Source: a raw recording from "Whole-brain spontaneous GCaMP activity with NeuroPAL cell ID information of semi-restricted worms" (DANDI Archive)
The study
The authors image nearly all head neurons of young adult C. elegans in 3D, without applied stimulation, to record how spontaneous activity is distributed over identified neurons. Identities come from NeuroPAL colour labels in a separate image, not shown here.

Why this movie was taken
It is one of a collection of such recordings from different worms, not chosen for any event, and may be uneventful. Animal 230928_02 (strain KDK92) is semi-restricted in a microfluidic device, so it may move. Left panel: GCaMP in neuronal nuclei, brighter when calcium rises. Right panel: the same field in TagRFP-T, a calcium-insensitive reference for nuclear position and movement. Each frame is a spinning-disk confocal maximum projection of 25 planes 1.5 µm apart, each plane smoothed by 0.8 px; pixels are 0.32 µm. The 200 frames run from 0 to 119.2 s, about 0.6 s apart, and are an excerpt (raw frames 199-398 of 1645), so 0 s is not the start of the recording. Contrast is fixed within each panel (gamma 0.7) but set separately for the two. Motion and bleaching are uncorrected; nuclei at different depths overlap, and the picture may be rotated or mirrored. No cells are labelled by name.

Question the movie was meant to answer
Without a stimulus, which nuclei, if any, change in GCaMP brightness, when, and are such changes distinct from movement seen in the red channel?

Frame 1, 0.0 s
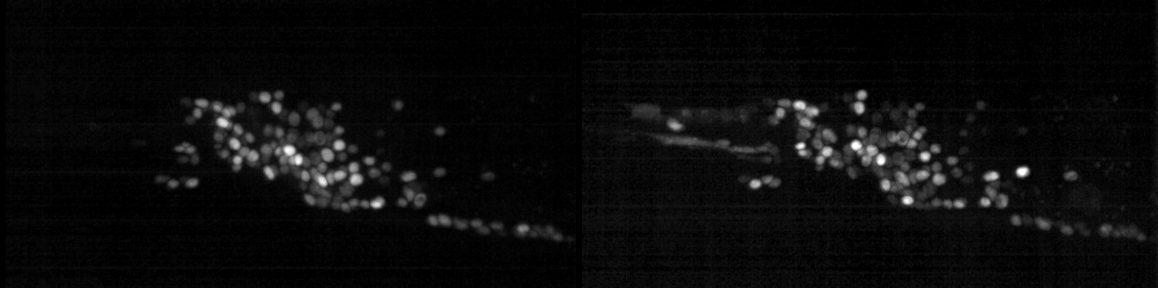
The system is the head nervous system of a young adult *C. elegans*: closely packed ganglia around the pharynx, whose neurons exchange signals through chemical synapses and gap junctions, mostly in the nerve ring. Many of these neurons signal with graded potentials. Depolarisation opens voltage-gated calcium channels, and nuclear GCaMP reports the resulting calcium rise, somewhat smoothed and delayed. In other whole-brain recordings, unstimulated worms show coordinated activity, with opposing groups of interneurons and motor neurons linked to forward and backward locomotor commands. This recording asks whether such spontaneous changes occur here, using TagRFP-T to separate calcium from movement.

The single-file nuclei trailing from the ganglia are probably ventral cord motor neurons, which would put the nose at the opposite end and the ventral side along that row. The few separate nuclei toward the nose probably belong to the anterior ganglion. The elongated TagRFP-channel signal there has almost no GCaMP counterpart, so it is probably non-neuronal tissue.

Neurons already differ widely in GCaMP brightness, but they differ in TagRFP-T too; one isolated posterior nucleus is bright in TagRFP-T yet dim in GCaMP. Expression, depth and overlap could explain much of this, so this frame gives a baseline and cannot show which neurons are active.

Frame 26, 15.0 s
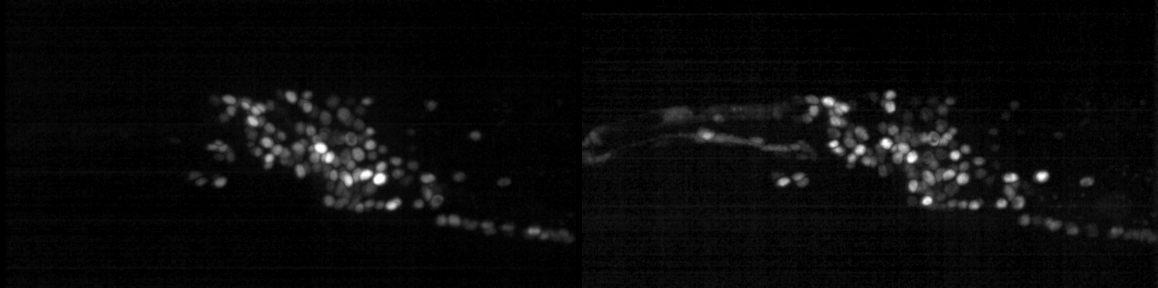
A few neurons in the posterior, ventral part of the head ganglia raised their calcium. The clearest nucleus was moderately bright at 0 s, brightened by about 7 s and stayed at the top of the display range through 15 s, so the shape of its plateau cannot be read. A close anterior neighbour rose too, by about half, while a bright central neuron was already high. TagRFP-T at these nuclei changed far less, so movement alone is unlikely to explain this. A rise held for several seconds suggests maintained depolarisation, probably driven by network input, rather than a brief pulse. A neuron about 5 µm dorsal of the central one did the reverse: its GCaMP peaked near 3.6 s and fell to a third by 12 s with steady TagRFP-T, a first hint of opposing activity.

The worm also moved in repeated strokes: the ganglia withdrew by 1.8 s, advanced toward the presumed nose by 6 s, withdrew by 9 s, advanced again and then jerked back about 15 µm between 13.8 and 15 s. They shifted more than the presumed ventral cord nuclei, so the tissue between lengthened and shortened, probably through body-wall muscle contraction. The pair's calcium did not rise and fall with these strokes. The neurons' identities are unknown.

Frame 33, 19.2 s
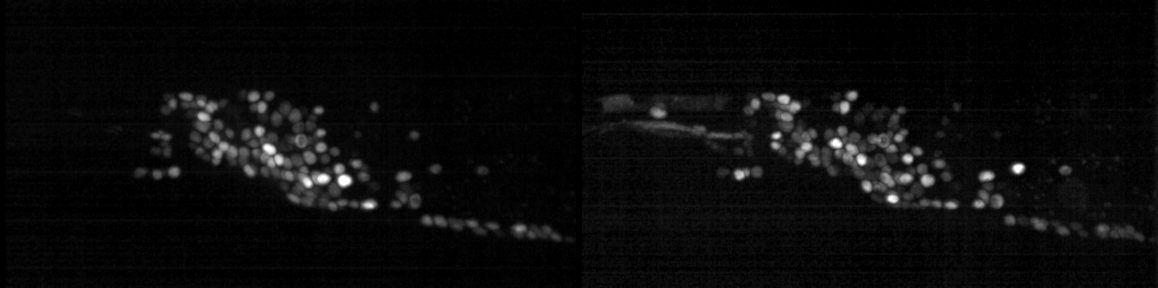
The posterior ventral neuron that raised its calcium earlier keeps it high, and its close anterior neighbour also stays bright. The signal persists while the head moves and TagRFP-T shows no matching change, so sustained depolarisation remains the likelier explanation, although slow GCaMP decay and nuclear calcium clearance could prolong it. A second neuron now starts to join the picture: the one just dorsal of the bright central neuron, dim at 12-14 s, roughly triples its GCaMP by 18-19 s while its TagRFP-T stays flat. It is therefore depolarising while the ventral pair is still active, so the two do not yet exclude each other.

Meanwhile the head re-extends in steps: the ganglia advance toward the presumed nose by 16.2 s, pause, slip back slightly by 18.0 s, then advance again to 19.2 s. Anterior nuclei travel farthest, the posterior ganglion less and the ventral cord least, so tissue stretches along the body axis, probably as body-wall muscles relax and recoil or contract elsewhere.

Because calcium stays high through both the earlier withdrawal and this advance, these neurons do not follow head displacement. They could still encode a slower motor command, such as forward or backward drive.

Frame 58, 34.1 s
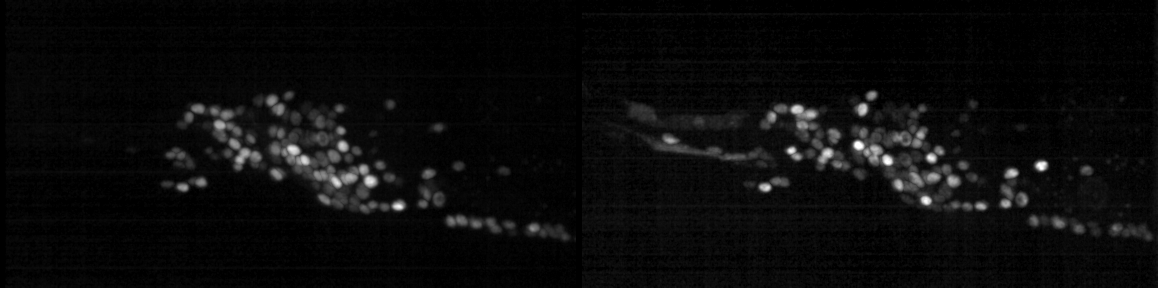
The network switches state: one group of neurons loses calcium while another gains it. The posterior ventral neuron's GCaMP stayed high through 24.0 s, fell by 26.4 s, was lowest near 30 s and is climbing again by 34.1 s. Its anterior neighbour and the bright central neuron dim and recover with it. TagRFP-T shows no matching loss, so calcium probably fell as these neurons repolarised and pumps cleared it. Over the same seconds the neuron dorsal of the central one peaks at about 25 s, a posterior dorsal neuron roughly triples its GCaMP by 25 s, and a neuron in the presumed anterior ganglion climbs more than fivefold from 18 s to a peak near 28 s, all without comparable TagRFP-T changes. At least one presumed ventral cord motor neuron rises about threefold by 29 s. In immobilised worms, forward-active and reverse-active neurons alternate in this way, including in the ventral cord (PMC7014571), so this is probably a switch of motor command, of unknown direction.

The head kept moving. The ganglia had drawn back by 21.0 s, extended noseward by 29.4 s and withdrew again by 30.5 s. None of these strokes has a counterpart in the slower calcium change. The tissue nearest the nose then tilted away from the presumed ventral side, probably a head bend.

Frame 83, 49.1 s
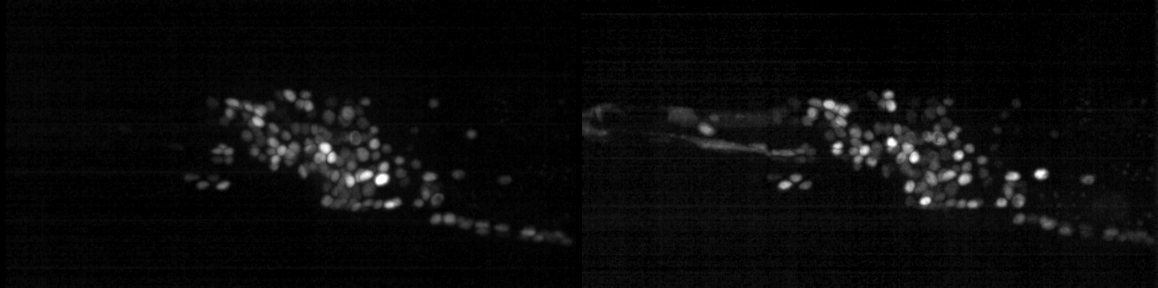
The same posterior ventral neuron enters a second sustained high-calcium episode as the opposing group falls silent. Its GCaMP is halfway up at 34.1 s and at the top of the display range from about 37 s to 49.1 s; its close anterior neighbour rises more slowly and is still climbing at 48-49 s, and the central neuron has recovered by about 38 s. TagRFP-T shows no matching change, so renewed depolarisation and calcium influx are likelier than movement. Meanwhile the anterior-ganglion neuron, the dorsal and posterior dorsal neurons and a ventral cord nucleus lose roughly half their GCaMP or more by about 42 s, with TagRFP-T largely unchanged. The decay of the anterior neuron takes some 15 s, slow enough to include gradual repolarisation as well as GCaMP and nuclear clearance. Two populations therefore trade places, as expected from mutual inhibition or a shared command of opposite sign, neither of which is visible. The nucleus at the posterior end of the adjacent ventral row dims in both channels near 42 s, so that change comes from position.

The head draws back by 41.9 s, advances noseward by 44.3 s and withdraws again by 49.1 s. The posterior neuron stays bright through both directions, so its calcium again does not track individual head strokes; it could still encode a slower motor state.

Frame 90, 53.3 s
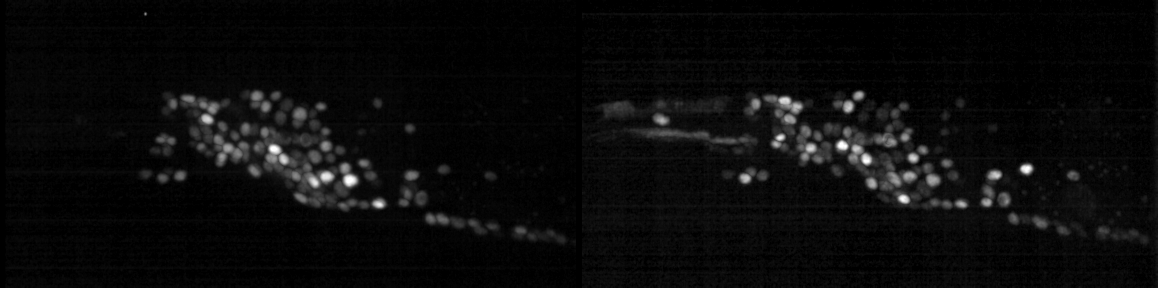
The posterior ventral neuron remains in its second high-calcium state, now for about 16 s at the top of the display range from 49.1 to 53.3 s, with no matching TagRFP-T change. Its anterior neighbour remains bright but dims slightly at the end. The opposing neurons stay quiet: the anterior-ganglion and posterior dorsal neurons are near their lowest GCaMP levels. Only the neuron dorsal of the central one perhaps doubles between 51 and 53 s with little TagRFP-T change, still far below its earlier peak and while the head moves fast, so this early rise is uncertain. At the posterior end of the ventral row a nucleus brightens by 52.7-53.3 s in both channels, so position explains it.

The head makes small back-and-forth movements, with the tissue nearest the nose curving toward the presumed ventral side around 50.3-51.5 s. It then advances noseward, fastest after 52.1 s. The ganglia travel more than 20 µm and the ventral cord only about 4 µm, so the intervening tissue lengthens again, probably through body-wall muscle relaxation and recoil. The neuron's sustained calcium through this stroke again separates its activity from rapid head movement.

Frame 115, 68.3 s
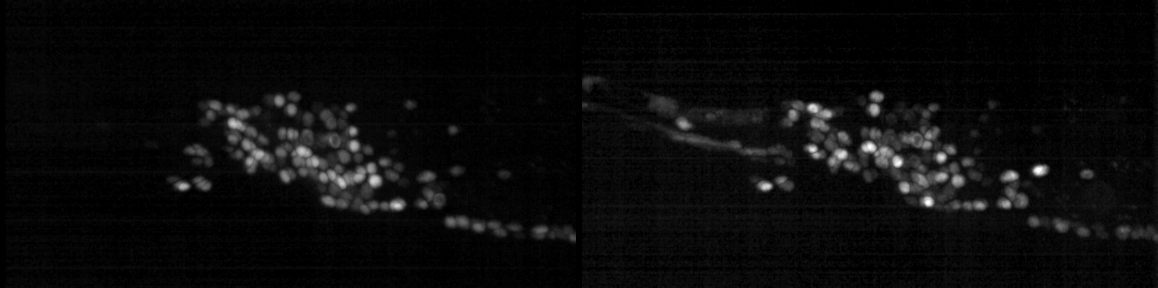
The network switches a second time: the ventral pair and central neuron leave their high state as the opposing group turns on. The posterior ventral neuron's GCaMP is still strong at 58.1 s, half lost by 61 s and no brighter than many neighbours by 65.9-68.3 s, while its neighbour and the central neuron reach their low point near 66 s. TagRFP-T changes much less, so repolarisation, with pumps clearing calcium faster than it enters, is the likeliest cause. The opposing neurons rise in sequence. The neuron dorsal of the central one passes half its peak by about 56 s, the posterior dorsal neuron by 57.5 s and the anterior-ganglion neuron by 60.5 s, peaking near 65 s before starting to fall; their TagRFP-T stays nearly level. A ventral cord nucleus also rises again. This repeats the earlier exchange with the same cells, which strengthens the case for two coordinated, opposing populations. That the dorsal neuron brightens before the pair falls suggests that it, or its input, is active early in the transition, though the order alone does not show cause.

The head withdraws by 56.9 s, re-extends slightly around 61-62 s and draws back again by 63.5 s. By 68.3 s the tissue nearest the nose tilts away from the presumed ventral side. These strokes are small and quicker than the calcium exchange.

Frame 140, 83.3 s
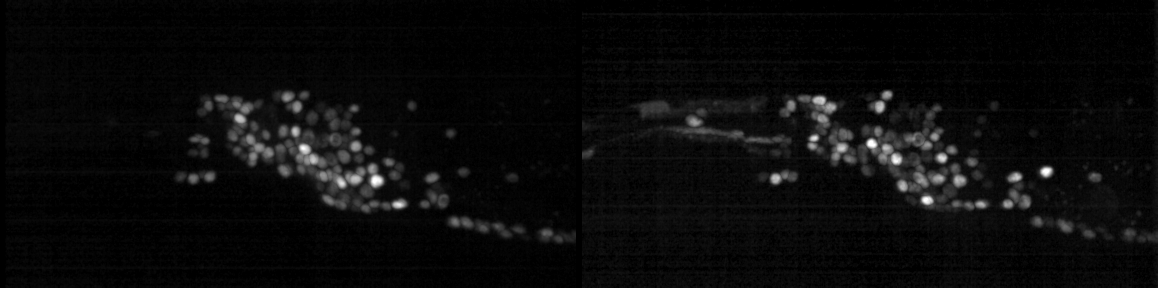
The posterior ventral neuron enters a third high-calcium episode while the opposing neurons fall. Its GCaMP is halfway up by about 70 s and at the top of the display range from about 74 to 83 s, without a matching TagRFP-T rise, so renewed depolarisation is likelier than movement. The central neuron recovers by about 73 s, and the anterior neighbour rises more slowly and less strongly, peaking near 80 s. The anterior-ganglion neuron's GCaMP is half lost by 72 s and near its lowest by about 80 s, and the dorsal and posterior dorsal neurons quieten too, all with steady TagRFP-T. Activity thus passes back to the first group, as it did a cycle earlier.

Near the end the next exchange begins: from about 79 s the neuron dorsal of the central one roughly quadruples its GCaMP by 83 s, while the neighbour starts to dim and the posterior ventral neuron is still high. The dorsal neuron has again risen before the posterior neuron falls, so it may act early in the switch, though a shared input could time both.

The head advances slightly by 73.7 s, draws back sharply by 79-80 s, its largest shift so far in this interval, and re-extends partly by 83.3 s. The nose-end tissue swings toward the presumed ventral side after 75.5 s. The posterior neuron stays bright through both directions.

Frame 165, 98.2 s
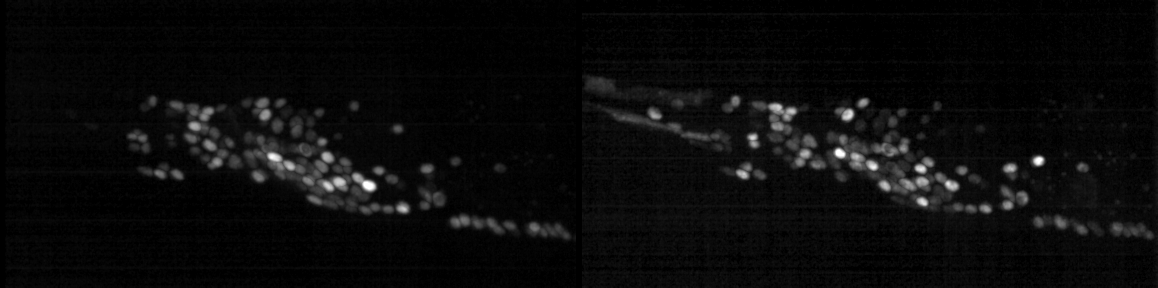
The network completes a third exchange: the ventral pair and central neuron fall and recover while the opposing group rises and falls. The posterior ventral neuron's GCaMP drops from about 84 s, is half lost by 85.7 s, lowest near 91.6 s, then climbs again, halfway by 95.8 s and clearly bright by 98.2 s. The central neuron follows closely and the anterior neighbour lags in recovery. TagRFP-T at these cells varies far less, so they probably repolarised and then depolarised again. The neuron dorsal of the central one is high from about 81 to 93 s, the posterior dorsal neuron peaks near 89 s, and the anterior-ganglion neuron rises about threefold to a peak near 90 s and has lost half its rise by 97 s. The same cells have now alternated three times, which makes chance or overlap unlikely. Common drive of opposite sign or mutual inhibition would both fit; neither is shown.

The head meanwhile strokes back and forth: the ganglia withdraw by 86.9 s, advance by 91.0 s, withdraw again by 92.2 s and then extend noseward to 98.2 s while the ventral cord barely moves. The nose-end tissue tilts away from the presumed ventral side from about 93 s, probably as a head bend. Several strokes fall within one calcium swing, so neither group tracks them individually.

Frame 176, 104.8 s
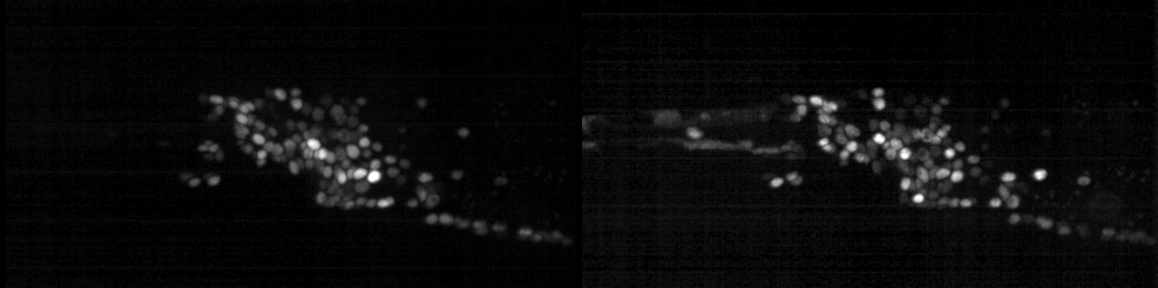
The posterior ventral neuron holds its calcium high, so its recovery by 98.2 s is the start of a fourth sustained episode. Its GCaMP is at the top of the display range through 104.8 s without a matching TagRFP-T change, suggesting that depolarisation still drives calcium influx. The central neuron stays bright and the anterior neighbour completes its rise, both with nearly level TagRFP-T, so these are shared calcium changes. The opposing neurons finish their decline: the anterior-ganglion, dorsal and posterior dorsal neurons are all dim in GCaMP by 104.8 s, although the anterior one remains bright in TagRFP-T. The network is back in the state seen in the earlier episodes.

The head withdraws abruptly by 99.4 s, re-extends by 100.6-101 s, holds nearly still to 103.6 s, then jerks back by 104.8 s. The posterior neuron stays bright through both strokes, again favouring a slower state over individual movements. Across the interval, the anterior ventral cord shifts noseward as the ganglia withdraw, shortening the tissue between them, and the nose-end tissue swings toward the presumed ventral side. Ventral body-wall muscle contraction could produce both, though no muscle activity is visible.

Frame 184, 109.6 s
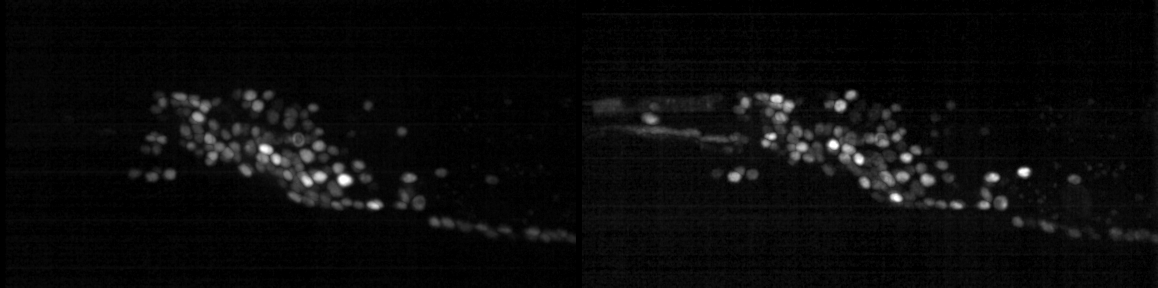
The posterior ventral neuron stays in its fourth high-calcium episode, its GCaMP at the top of the display range throughout with no matching TagRFP-T change. The central neuron and the anterior neighbour stay bright beside it. The opposing group stays low: the anterior-ganglion and posterior dorsal neurons hold about 40 units of GCaMP or less, a quarter to a third of their earlier peaks. The neuron dorsal of the central one shows only a small bump near 107-108 s, far short of its earlier rises, and the ventral state persists. The nucleus at the posterior end of the ventral row brightens by 109.0-109.6 s in both channels, so position rather than calcium explains it.

The head withdraws a few micrometres more by 105.4 s, wavers until 107.8 s, then extends quickly noseward. Anterior nuclei travel about 18 µm, posterior ones about 11 µm and the ventral cord hardly advances, so the ganglia themselves elongate and their nuclei spread apart. Body-wall muscle relaxation and elastic recoil probably allow this stretch. The posterior neuron was already active well before this stroke, so the stretch did not trigger its high state.

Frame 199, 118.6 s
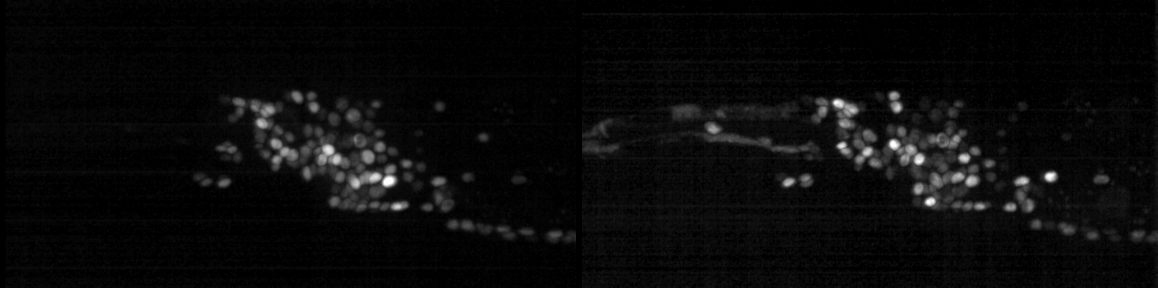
The posterior ventral neuron remains in its fourth high-calcium episode, now more than 20 s long and longer than the third. Its GCaMP stays at the top of the display range through two withdrawals and an extension, with no matching TagRFP-T change, so neither individual head strokes nor opposite bends switch it off. The central neuron and anterior neighbour also stay bright; the central one's brief dip around 112-114 s appears in TagRFP-T too, so it reflects position. The opposing anterior-ganglion, dorsal and posterior dorsal neurons stay at their lowest GCaMP levels, so the two groups remain clearly separated. The nucleus at the posterior end of the ventral row dims and recovers in both channels, again a position effect.

The head withdraws by 112.0 s, re-extends by 115.0 s, nearly pauses, then jerks back by 118.6 s. The ventral cord drifts rearward even during re-extension, so the intervening tissue stretches from both ends. The nose-end tissue tilts away from the presumed ventral side by 111.4-112.6 s and swings back by 118.6 s, probably through alternating dorsal and ventral muscle contraction.

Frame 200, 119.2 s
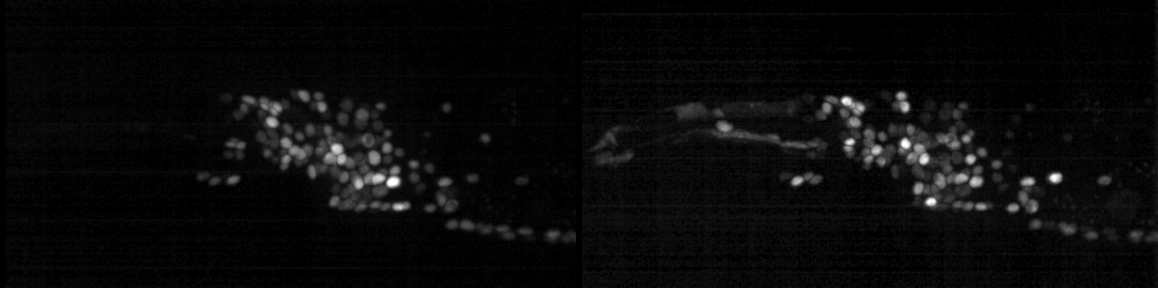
The posterior ventral neuron ends this excerpt still in its fourth high-calcium episode, about 23 s after GCaMP passed halfway on its last rise, so its duration can only be given as a minimum. Its neighbour and the central neuron also remain bright, and the opposing anterior-ganglion and posterior dorsal neurons remain dim. I see no clear new rise or fall in GCaMP, though 0.6 s is short for a nuclear calcium change.

The withdrawal continues unevenly: dorsal, central and anterior nuclei slide 2-3 µm rearward, the posterior ventral neuron about 1.3 µm, and nuclei of the ventral row hardly at all. The ganglia therefore shear between their dorsal and ventral sides, and the nose-end tissue curves further toward the presumed ventral side. Unequal dorsal and ventral muscle tension, or contact with the device, could cause this.

Over the excerpt, two groups of neurons have alternated in states that outlast many head strokes. That supports slow, spontaneous network-driven activity, although the cells' identities and inputs remain unknown.

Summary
The head ganglia form a recurrent network in which depolarisation opens calcium channels, and nuclear GCaMP reports the resulting calcium rise, smoothed and delayed. Two groups of neurons alternated slowly. In the first, a posterior ventral neuron, its close anterior neighbour and a bright central neuron were high together from about 5 to 24 s, 36 to 59 s, 73 to 84 s, and 97 s to the end, with low points near 31, 66 and 91 s. In the second, an anterior-ganglion neuron rose three- to sixfold with peaks near 28, 65 and 90 s, together with a posterior dorsal neuron, a neuron just dorsal of the central one, and at least one presumed ventral cord motor neuron. Such long states suggest sustained depolarisation from network input, with pumps clearing calcium when influx falls. In immobilised worms, forward- and reverse-active neurons are opposed in this way, and the signal reaches the ventral cord (PMC7014571); these groups are probably similar, but their identities are unknown. Meanwhile the head repeatedly extended, withdrew and bent, probably through body-wall muscle contraction and recoil, several strokes per calcium state.

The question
Yes, for a subset of nuclei. Of 40 nuclei that could be followed well through the movement, about ten changed GCaMP at least twofold while TagRFP-T varied by less than half. The posterior ventral nucleus is among the brightest in its high states and reaches the display ceiling, so its true amplitude is larger than it looks and its plateaus cannot be read. The anterior neuron is the cleanest case: it is isolated, its GCaMP changes several-fold and its TagRFP-T by under 20%. The changes are distinct from movement: the central neuron's GCaMP has essentially no correlation with the fore-and-aft position of the ganglia. Apparent changes at the posterior end of the ventral row occur in both channels and are position effects. Crowded nuclei merge in the projection, so weaker activity could be missed, and NeuroPAL identities are needed. Another worm of the same study also shows slow, opposed GCaMP states lasting tens of seconds, so this is not peculiar to this animal.

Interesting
1. The two groups alternate three times in two minutes, with low points of the first group about 36 and then 25 s apart. Confidence in the opposition is high, in a regular rhythm low. Mutual inhibition, or one command reaching the groups with opposite sign, would explain it. The full 1645-frame recording would test regularity, and silencing candidate command neurons would test the source.

2. The neuron dorsal of the central one reaches half its peak about 5-9 s before the posterior ventral neuron has half fallen, in all three exchanges; the anterior neuron follows some 4-7 s later. It may mark, or help trigger, the end of the first state. The order is clear, though display clipping delays the apparent fall; cause is unknown. Lagged correlations over the whole recording, then inhibiting this cell once identified, would test it.

3. One isolated posterior nucleus is bright in TagRFP-T but dim in GCaMP throughout, without a calcium swing. It could hold calcium low or express little GCaMP. The mismatch is clear, its cause unknown. Optogenetic depolarisation, or GCaMP measured at saturating calcium, would separate these.

